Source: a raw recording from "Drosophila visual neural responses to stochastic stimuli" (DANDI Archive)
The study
The authors manipulate ion channel expression in single cell types of the fly motion-detection circuit, to ask how the timing of excitatory and inhibitory inputs sets the speed tuning of direction-selective T4 and T5 cells. T4 (light edges) is excited by Mi1 and Tm3 and inhibited by Mi4 and CT1.

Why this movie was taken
It is one of many recordings collected to measure visual responses of circuit neurons in control and manipulated flies; it was not chosen for what it shows. A living female Drosophila with the potassium channel slowpoke overexpressed in Mi1 was imaged in the optic lobe by two-photon microscopy (930 nm). Mi1 axons express GCaMP6f, brighter when calcium rises. One fluorescence panel; scale not recorded. The session used visual stimuli, but what was shown during this clip, and when, is not stored. The clip is an excerpt (raw frames 2897-3676 of 11577), 4 averaged per frame, about 0.31 s apart, 0 to 59.69 s, at the stated 13 Hz (the series header says 3 Hz, taken to be an error). Frames appear already motion-corrected, so jumps or black margins may remain; 1 px smoothing, fixed contrast, no bleaching correction. Horizontal stripes or uniform flicker are probably stray stimulus light.

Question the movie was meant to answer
Does calcium in these Mi1 axons change during the session and, if so, where and with what time course?

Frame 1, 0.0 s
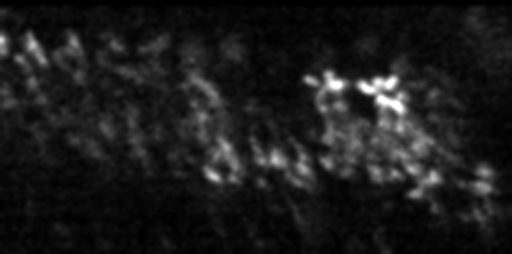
The Mi1 axons in this living fly's medulla sit in a repeating columnar array, and this frame catches them with very uneven GCaMP6f signal. From other work, each visual column has one Mi1 cell. When light rises, L1 hyperpolarizes and Mi1, freed from inhibition, depolarizes. This sign inversion is not a single synapse: glutamatergic GluClα and GABAergic Rdl inhibition both shape it, and Mi1 still responds when GluClα is removed from it alone (PMC6845231). Calcium then enters its terminals, which release acetylcholine onto T4 dendrites in layer M10. Slowpoke is a calcium-activated potassium channel; overexpressing it should add repolarizing current as voltage and calcium rise, probably making Mi1 responses briefer or smaller and shifting when T4 is excited relative to its Mi4 and CT1 inhibition. The recording probes whether, where and how fast calcium changes.

At this moment a small group of neighbouring columns is by far the brightest, with intense swellings at one end of their arbors, thinner neurites running across the neuropil, and a row of dimmer swellings at the other end. These two tiers probably are separate synaptic layers, although I cannot name them from this view. Other columns remain faint. One frame cannot separate high calcium from stronger GCaMP expression or better focus, so this is a baseline, not yet evidence of a response.

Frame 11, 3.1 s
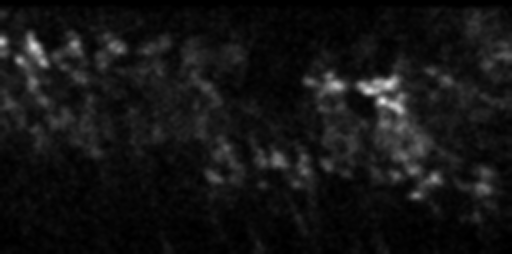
Calcium probably falls in many of these Mi1 axons over the 3 s, but not in all of them together. The brightest column group and the neighbouring lower-tier swellings hold their signal to about 0.6 s, then dim by 1.5 to 2.2 s. They recover partly at 2.5 s and are dim again at 3.1 s. Within the bright group, one side fades by 1.5 s while the other stays intense until after 2.5 s. Distant upper-tier terminals have meanwhile regained most of their signal, and faint arbors beyond the bright group appear at 3.1 s.

This unevenness argues against a uniform light or laser change and fits columns seeing different local luminance. GCaMP6f decays within hundreds of milliseconds, so the slower fall is not just indicator lag. A small focus shift could still contribute, particularly to the newly visible arbors. The first frame therefore may have caught raised calcium rather than a resting baseline. Without a control or stimulus timing, none of this can be assigned to slowpoke.

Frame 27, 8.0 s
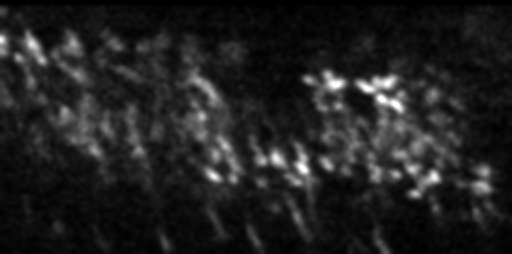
Mi1 axons brighten sharply at about 8 s, and calcium probably rises in one set of columns while it falls in another. The bright column group fades unevenly to a low at 7.1 to 7.4 s, then roughly quadruples its signal by 8.0 s at both tiers. The lower-tier swellings beside it and a mid-array arbor lead slightly: at 7.7 s they already have about 70% of their 8.0 s signal, the group only about 55%. Such a staggered rise is what neighbouring columns would show if local brightening released them from inhibition one after another.

Other columns go the opposite way. The oblique neurite beyond the group, visible from about 3 to 7.1 s, fades by half and gives way to different puncta, and one distant upper-tier terminal ends more than 40% below its 6.5 s level while its neighbours only about match theirs. A uniform light or laser change cannot do this. A depth shift could swap structures in this way, but sideways the axons stay put to within a twentieth of the column spacing. A single exchange cannot decide between depth and opposite calcium changes.

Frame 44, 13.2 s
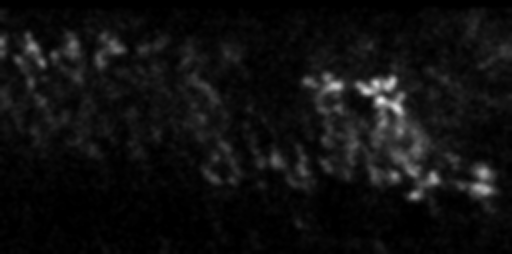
Calcium probably falls in these Mi1 axons at different times in different columns. The bright column group brightens further to 8.9 s and stays intense to 12.9 s. The neighbouring lower-tier swellings and the mid-array arbor instead begin fading by 9.5 s and lose about half their signal by 11.1 s, when the group has lost only about a quarter. GCaMP6f unbinds too quickly to account for that multi-second fade. In other work, Mi1 answers a light step with a calcium peak that settles to a plateau within 2 s (PMC6845231), so the lower-tier swellings could be relaxing after such a peak while the group holds its drive, or the columns could be receiving different light.

The drop at 13.2 s is different. Within one frame nearly every column loses signal, the group's arbors about half, its upper swellings about a third, and the distant upper-tier terminals a third or more. That shared step may be a field-wide dimming that restores inhibition, or a change in excitation light. The swellings keep their shape and arrangement throughout, so movement is not needed to explain the slower divergence. Slowpoke could speed repolarization, but this clip cannot test that.

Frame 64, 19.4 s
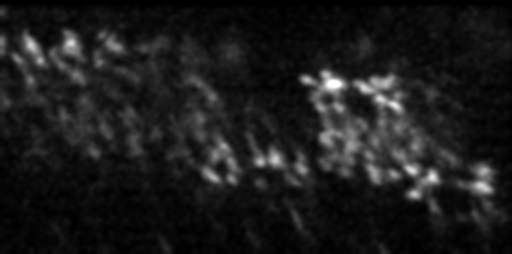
Calcium probably falls and then rises again in the bright Mi1 column group, so these cells would repolarize and depolarize within about 6 s. Their swellings dim in irregular steps from 13.2 s to a low at 16.3 to 16.6 s, recover by 17.5 s and keep brightening to 19.4 s. The recovery to 17.5 s is shared by nearly every column. The later rise is selective: the group gains about a quarter while the distant upper-tier terminals lose signal. It also favours the side that was dimmer at 13.2 s, as expected if columns receive different local light.

The oblique neurite runs in opposite phase. It returns between 13.2 and 13.8 s, holds to 17.5 s and has lost three quarters of its signal by 18.2 s, together with one distant terminal. These switches fall about 10 s after the previous ones near 2.6 and 7.5 s. Other flies in this dataset, unmanipulated controls included, show the same 10 s rhythm, so an external visual cycle is a better timer than spontaneous brain movement. The 8.0 s exchange is therefore more likely opposite calcium changes in different columns, although a stimulus-locked depth shift is not excluded.

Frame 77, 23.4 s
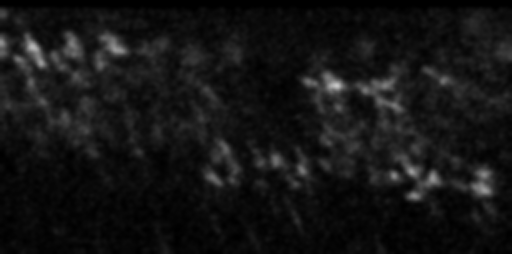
The bright Mi1 column group probably repolarizes in two phases, with calcium easing slowly at first and then falling fast. Its arbors dim gradually after about 20 s, along with the neighbouring lower-tier swellings, while its upper swellings stay strong to 22.8 s. By 23.4 s the upper swellings have lost about 40% and the arbors slightly more. A fall within 0.6 s is compatible with GCaMP6f decay after calcium entry stops, as local dimming could cause by restoring inhibition.

Other columns have already turned the other way. Two distant upper-tier terminals double between 21.5 and 22.8 s while the group is flat, and even after the final drop, in which they lose a quarter to a third, they remain at least 50% above their 21.5 s level. The last step therefore has a shared component, but the handover from one set of columns to another does not.

The oblique neurite reappears at 22.8 s and is clear relative to the group from 23.2 s, about 10 s after its previous return. The sustained-then-abrupt course and this regular timing together suggest recurring visual drive to columns that see the light at different times.

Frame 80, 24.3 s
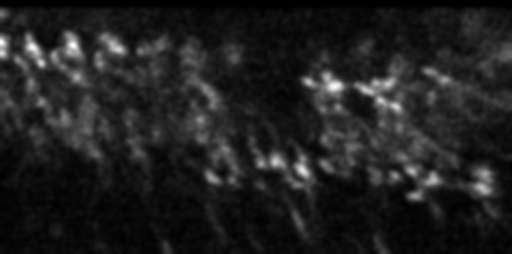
The whole Mi1 array brightens almost together, so a brief shared event now rides on the slower alternation between columns. Nearly every column first loses about a quarter of its signal for one frame at 23.7 s, then gains strongly by 24.0 to 24.3 s. By 24.3 s the bright group exceeds its 23.4 s level by about half or more, the neighbouring lower-tier swellings double, and the distant upper-tier terminals and the far lower-tier pair gain a third or more. Many columns depolarizing together, after a field-wide brightening lifts their inhibition, could do this, and GCaMP6f can rise this fast.

The oblique neurite gains along with the bright group here. That does not cancel their opposite slow phases, because a shared gain on every column would lift both. Such a gain could also come from excitation light or sampling rather than calcium. The unequal gains argue for some calcium, but the near-simultaneous timing argues that at least part is common. The rise follows the trough within 0.6 s, much faster than the preceding slow fade; slowpoke's contribution cannot be separated here.

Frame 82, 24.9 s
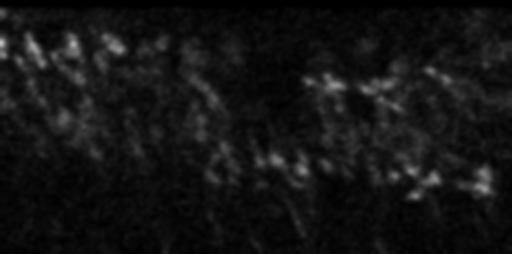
The Mi1 array loses signal together within 0.6 s, so the rise at 24.3 s was a brief shared transient rather than the start of a sustained response. By 24.9 s the bright group has lost about half its signal, the neighbouring lower-tier swellings, the oblique neurite and the distant upper-tier terminals about 40%, and the far lower-tier pair about 30%. Calcium leaving the terminals after Mi1 repolarizes could be this fast with GCaMP6f, as restored inhibition or potassium efflux would cause; added slowpoke current could contribute, but that is a guess without a control.

The terminals stay in place, so lateral movement does not explain the loss. Because columns in opposite slow phases fall in nearly the same proportion, a common cause is likely: either a field-wide dimming seen by all columns, or a change in excitation light. The small differences, greatest loss in the group and least in the far pair, leave room for local calcium on top of it.

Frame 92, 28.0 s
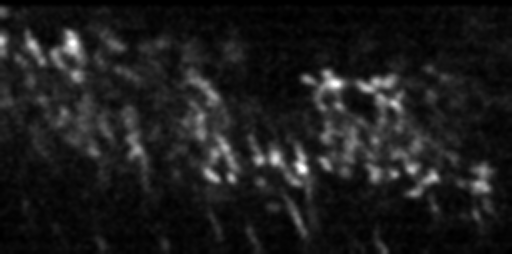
Different Mi1 columns exchange activity again at about 27.9 s, after a shared rise and fall. First nearly every column brightens to 25.8 s, dims abruptly at 26.2 s and recovers by 26.8 s. The oblique neurite, distant terminals and bright group all follow this, so a common change in light level explains it as well as common depolarization.

Then, between 27.4 and 28.0 s, the columns part. The bright group gains about half at both tiers, along with the neighbouring lower-tier swellings and mid-array arbor, while the oblique neurite and one distant upper-tier terminal lose half. The terminal next to that one brightens by a third over the same frames. No single light or laser change can drive neighbours in opposite directions; calcium rising in columns that meet brighter light and falling in columns that meet darker light can. This exchange comes about 10 s after the last one at 17.7 s and about 20 s after the one at 7.5 s. The axons keep their sideways position through it, so the regular timing points to a visual cycle more than to a wandering focus, though a stimulus-locked depth shift could still add to it.

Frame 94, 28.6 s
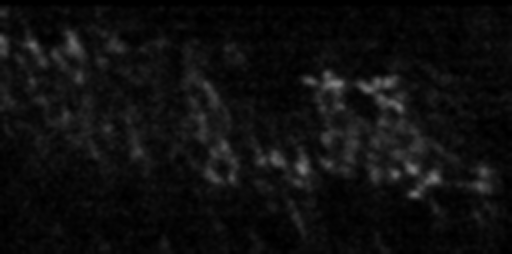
Mi1 axons across the array lose signal together within 0.6 s, so the bright state at 28.0 s was interrupted at once, but repolarization is only one explanation. The fall takes two successive steps, at 28.3 and 28.6 s. The bright group and the oblique neurite lose about half, the neighbouring lower-tier swellings and the mid-array arbor nearly 60%, and the distant upper-tier terminals from about half to almost two thirds. Calcium clearance after restored inhibition could be this fast with GCaMP6f, and a field-wide dimming would reach all these columns.

However, columns that were just moving in opposite directions now fall in similar proportion, and the diffuse signal between columns drops too. That favours a shared component, in light level or in how much fluorescence is collected. The swellings and the mid-array loop stay recognizable in place, so movement is not needed to explain the dimming. This shared fall is distinct from the exchange just before it, which it neither supports nor weakens.

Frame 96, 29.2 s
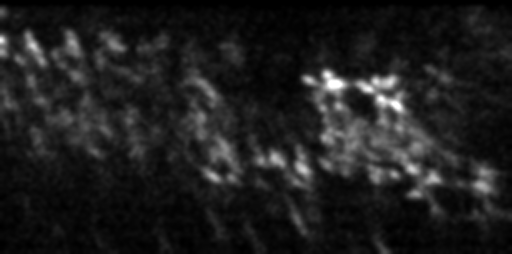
Mi1 axons regain signal within 0.6 s, and the bright column group gains most, so calcium probably resumes the selective rise that the 28.6 s dip interrupted. By 29.2 s the group has grown almost threefold from the low and exceeds its 28.0 s level by more than a third. The neighbouring lower-tier swellings and mid-array arbor only double, ending slightly below 28.0 s, and the distant upper-tier terminal that had brightened at 28.0 s stays nearly 40% below it. One change in light or laser power would bring every column back to the same fraction of its earlier signal, so the columns must differ.

The rebound itself is shared and starts everywhere by 28.9 s, so part of it is a common gain, as in the fall before it. The group's swellings keep their outline and position, as expected for calcium. Fine arbor detail fills in as they brighten, which brighter processes would show without any change in focus. Local light lifting inhibition of the group's columns, while others pass their peak, fits this best. Slowpoke's part cannot be separated from that drive.

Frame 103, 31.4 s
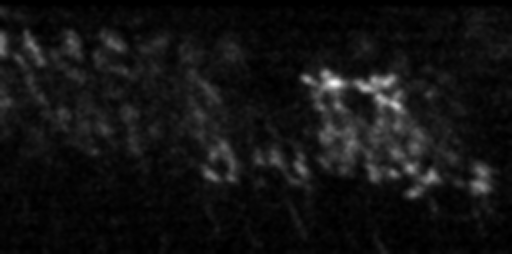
The Mi1 array goes through two shared falls in signal, while the bright group slowly gains on its neighbours. After holding to 29.5 s, the axons dim to a low at 30.2 s, recover by 30.8 s and fall again by 31.4 s. The bright group, the neighbouring lower-tier swellings and the distant terminals all take part and stay in place.

Field-wide brightness changes lifting and restoring inhibition could drive this, and GCaMP6f is fast enough to follow. Added stray light alone is unlikely, because the axons dim far more than the empty background. Laser power could still scale the whole array.

Beneath the shared falls the columns differ. Comparing the two peaks, the group is about 10% brighter at 30.8 than at 29.5 s, while the neighbouring lower-tier swellings are about 20% dimmer and the mid-array loop and arbor are slightly dimmer. The same order appeared after 9 s, when those swellings also faded ahead of the group. Calcium is probably already ebbing in the neighbours while the group's columns stay driven. Slowpoke's contribution remains untested.

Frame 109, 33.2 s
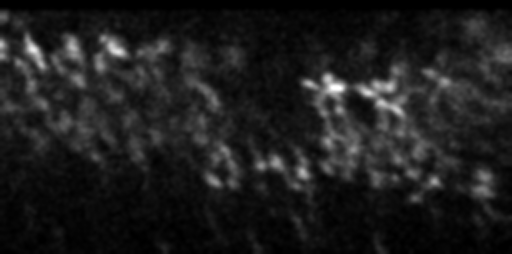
The Mi1 columns diverge after a shared rise, with calcium probably climbing in one set while it eases in another. From a low at 31.7 s nearly all axons brighten, and the bright group peaks at 32.3 s. The whole array dips at 32.6 s, then recovers unevenly. By 33.2 s the distant upper-tier terminals exceed their 32.3 s level, one of them by more than half, whereas the bright group's arbors and lower swellings stay below theirs. No single change in laser power or stray light could do this; different local light input, releasing some columns from inhibition but not others, could.

The oblique neurite returns at 32.9 s with fine processes beyond the bright group and has doubled over its 32.3 s signal by 33.2 s, when a branch also shows above the group's upper swellings. Its return comes 9.5 to 10 s after the one near 23.2 s, and with it the distant terminal that shares its phase. Neurites and whole terminals recurring on this schedule fit columns activated in turn by a repeating visual pattern. A depth shift on the same schedule cannot be ruled out, although the main swellings keep their arrangement.

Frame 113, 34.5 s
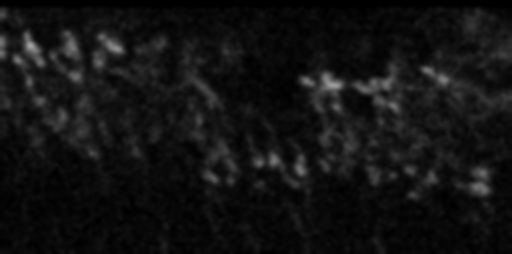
Calcium probably falls in the bright Mi1 group over about 1 s, as expected if these columns repolarize when local light drops and inhibition returns. The group's arbors and lower tier have lost more than half their signal between 33.5 and 34.5 s, and its upper swellings nearly half on their stronger side. The swellings keep their arrangement, and the fall is within GCaMP6f's range.

Much of the drop is shared. Every column dims at each step, and none recovers by 34.5 s: the distant upper-tier terminals and the neighbouring lower-tier swellings lose about 40 to 45%, and the oblique neurite and the far lower-tier pair a little less. The selective part is therefore the modest extra loss in the bright group, which continues its decline relative to the rest, and the comparatively persistent neurite, which was gaining on the group before the shared fall began. A field-wide dimming or a change in excitation light could supply the common part. A steady exchange of local light between the two sets of columns could supply the rest, with the neurite's columns now the favoured ones.

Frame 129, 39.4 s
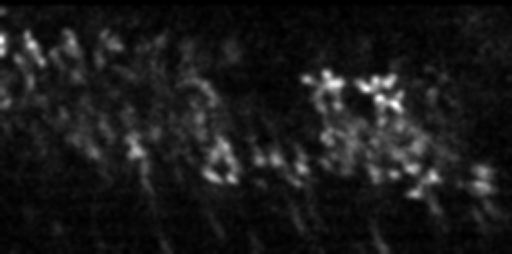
The bright Mi1 group probably repolarizes further and then depolarizes again, with calcium refilling its terminals and arbors over about 3 s. Its swellings sink to a low at 35.7 s, recover through 36.9 and 37.8 s, pause at 38.5 s and become intense at both tiers by 39.4 s. Local brightening that lifts inhibition could drive this. The distant upper-tier terminals lose far less in the low, yet fall more than the group toward 38.5 s, so one laser or light-level change cannot explain both.

The exchange between columns comes at about 38.0 s, again close to 10 s after the last. Between 37.5 and 38.5 s the oblique neurite loses two thirds of its signal, and so does the distant terminal that shares its phase, while the group gains about a quarter. The group's largest step comes later, between 39.1 and 39.4 s, with its swellings unchanged in arrangement, when the mid-array loop rises too but the neighbouring lower-tier swellings gain little. The group's low also lasts while the axons hold their sideways position, so a change of depth is a less likely cause than columns losing and regaining their light drive in turn.

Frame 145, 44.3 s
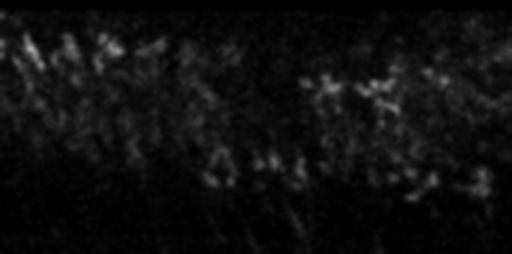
Calcium probably stays raised in the bright Mi1 group for about 4 s, then falls fast, as if these columns depolarize through one sustained episode and then repolarize. Their swellings brighten to 39.7 s, ease by 40.3 s, hold through 41.8 s and spike at 42.8 s; by 44.3 s the group has lost about 60% of its 42.5 s signal, its arbors most. This is the sustained-then-abrupt course seen before 13.2 and 23.4 s, and restored inhibition after local dimming could end it.

The 42.8 s spike lasts one frame and lifts nearly all columns, so it includes a common light-level or excitation component. The loss beneath it is selective: over the same 42.5 to 44.3 s one distant upper-tier terminal is unchanged and another gains about half. The oblique neurite overtakes the group's decline at about 43.2 s, on the 10 s schedule of its earlier returns. Its apparent overlap with the group at 42.8 s is the shared spike and does not contradict their opposite slow phases. Calcium entry passing from the group's columns to others explains this without a focus change. Slowpoke's part in the fast fall remains untested.

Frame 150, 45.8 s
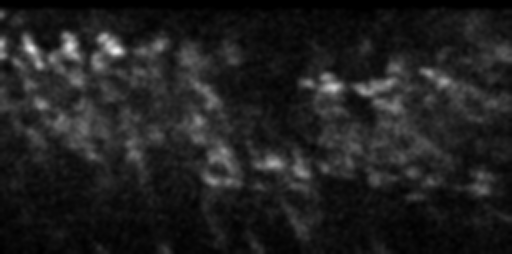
Signal rises across the whole Mi1 array over about 1.2 s, most in the columns that were already gaining, so calcium probably climbs there on top of a shared change. Nearly every column stays low at 44.6 s, brightens to 45.2 s, dips at 45.5 s and brightens again at 45.8 s. Relative to 44.3 s, two distant upper-tier terminals and the neighbouring lower-tier swellings at least double, the bright group's arbors double from their very low level, its upper swellings gain half to three quarters, and the lower-tier process beneath the group and the far pair gain less than half. Brighter light across many columns, releasing Mi1 from inhibition to different degrees, would fit.

The stepping is common to columns in opposite slow phases, including the oblique neurite and the bright group, and the last step also lifts the diffuse signal between axons. Light level or excitation may therefore supply much of it. Fine detail looks softer at 45.8 s, most clearly in the lower-tier process beneath the group, so its small gain may be underestimated. The neurite's brightening along with the group is part of this common rise and says little about their slower alternation.

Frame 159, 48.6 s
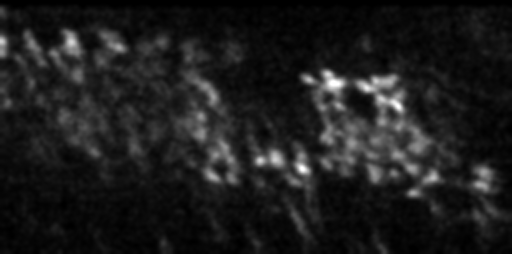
Calcium probably rises selectively in the bright Mi1 group by 48.6 s, as expected if these columns depolarize when local brightening lifts their inhibition. From the low at 48.0 s, the group becomes intense at both tiers within 0.6 s. The neighbouring lower-tier swellings and far pair also brighten, while the distant upper-tier terminals recover only partly and stay below their 45.8 s level. One laser-power or light-level change cannot produce both.

The earlier changes are shared: nearly every column spikes at 46.2 s, is much dimmer by 46.5 s and rises again at 47.4 s. Then, between 47.7 and 48.0 s, the columns separate. The oblique neurite loses half its signal and two distant terminals about 40%, while the group loses only about a tenth. So one set of columns turns off about 0.3 s before the other turns on, as at 38.0 s, and again about 10 s after the previous exchange. The axons hold their sideways position through it. Columns losing and gaining their light drive one after another would give this order; a depth shift would have to repeat on the same clock.

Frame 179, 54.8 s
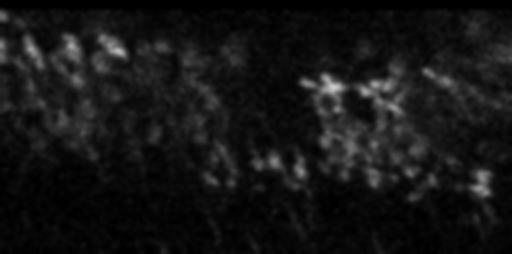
Calcium probably stays raised in the bright Mi1 group for about 4 s and then falls over 2 s, as if these columns hold a depolarization until local light drops and inhibition returns. Their swellings peak at 49.2 s, dip by 50.5 s, peak again between 51.1 and 52.6 s and have lost nearly half their signal by 54.8 s. The neighbouring lower-tier swellings follow another course: they lose almost half by 50.2 s, regain only part of it at the second peak and have lost less than the group by 54.8 s. Two distant upper-tier terminals end close to their 52.6 s level. One laser-power or light-level change cannot explain all three.

Within the group, the side nearest the oblique neurite loses most. The neurite itself returns from 53.1 s, about 10 s after its previous return, and gains half by 54.8 s while the group fades, with a branch reappearing above the upper swellings. The loss therefore appears to spread from the columns nearest the neurite, as it would if a light boundary crossed the array. The swellings keep their arrangement, so a focus shift is the weaker explanation. Slowpoke's effect on this decay remains untested.

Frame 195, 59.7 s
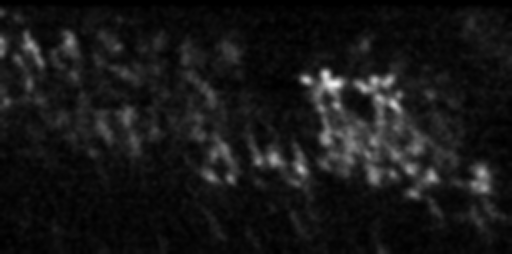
Calcium probably rises again in the bright Mi1 group near the end, as expected if these columns depolarize when local brightening lifts their inhibition. Their swellings and arbors dim by 55.7 s, join array-wide rises at 56.3 and 57.8 s with lows between, then climb from 58.2 to 59.7 s to about two thirds of their 52.6 s level. The distant upper-tier terminals do the opposite: having peaked between 56.3 and 57.8 s, they fall sharply by 58.2 s, and one has lost about three quarters of its signal by 59.7 s. No single laser-power or light-level change explains both.

The oblique neurite fades at about 57.7 s, again close to 10 s after its previous loss, and the group's sustained rise follows within about a second. The narrowing margin here comes from the motion correction and not from the brain, because the axons keep their raw position sideways. Depth alone is unmeasured, but a spontaneous shift would not keep time. The clip therefore supports calcium rising and falling in one set of Mi1 columns as it does the reverse in another, on a regular cycle; what the fly saw, and slowpoke's effect, remain unknown.

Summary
Each visual column holds one Mi1 cell. From other work, brightening hyperpolarizes L1 and frees Mi1 from glutamatergic and GABAergic inhibition (PMC6845231), so Mi1 depolarizes. Calcium then enters its terminals, which excite T4. Overexpressed slowpoke should oppose this depolarization.

Here two sets of columns alternate on a 10 s cycle. One neighbouring column group is bright at both tiers from about 8 to 13, 18 to 23, 28 to 33, 38 to 43, 48 to 53 s and again from 58 s, averaging about 1.75 times its signal in the other half. An oblique neurite beyond it, with some distant terminals, does the opposite; the neurite is more than twice as bright in its own half. Other columns peak in between, the lower-tier swellings beside the group 1.5 to 2 s before it. Declines in the group are often slow, then abrupt. On top of this, one- to two-frame dips and rebounds scale all columns in similar proportion at the same moment, and may reflect field-wide light or excitation power.

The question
Yes, calcium in the Mi1 axons very probably changes. It does so column by column, on a 10 s cycle with bright states of about 5 s and onsets of about 0.6 to 1 s. The exchanges fall near 7.5, 17.7, 27.9, 38.0, 48.2 and 57.7 s, when the neurite's set goes off and the group comes on, and near 2.6, 13.4, 23.2, 32.8, 43.2 and 53.1 s in reverse. Opposite changes in neighbouring terminals exclude a uniform light or laser change. The axons keep their sideways position across every exchange, and five other flies, two controls among them, show the same 10 s rhythm, so spontaneous brain movement is unlikely. The frames at 39.4 and 52.6 s show the group's high state, and 7.1 and 35.7 s the low one.

A depth shift locked to the stimulus is not excluded, and the brief array-wide flickers cannot be assigned to calcium. The rhythm suggests a repeating stimulus, but its content is unknown, slowpoke's effect cannot be read from this clip, and all durations depend on the 13 Hz rate.

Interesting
1. The columns peak in a graded order that repeats each cycle: neurite and far terminals, then intermediate arbors, the mid-array arbor and lower-tier swellings, then the bright group. A light pattern crossing the visual field, or alternating between places in it, could activate columns in turn. I am sure of the order and rhythm, moderately sure of a visual cause. Stimulus logs and receptive-field mapping would test it; volumetric imaging with a calcium-independent red marker would settle depth.

2. In the group's declines (near 13, 23, 34, 44 and 55 s) the upper swellings keep a larger fraction of their signal than the arbors. Calcium entry or clearance, or slowpoke density, might differ between Mi1 compartments. Confidence is low, because diffuse out-of-focus signal in the arbors could mimic this. Layer-by-layer imaging of single Mi1 cells, with tagged slowpoke and control flies, would test it.

3. The lower-tier swellings beside the group rise first and then sag within a few seconds, whereas the group holds a plateau. In other work Mi1 answers a light step with a peak that settles within 2 s (PMC6845231). Columns may be getting steps and sustained light respectively, or differ in slowpoke level. Confidence is moderate that they differ, low on why. Local flashes delivered to each column, in slowpoke and control flies, would help.

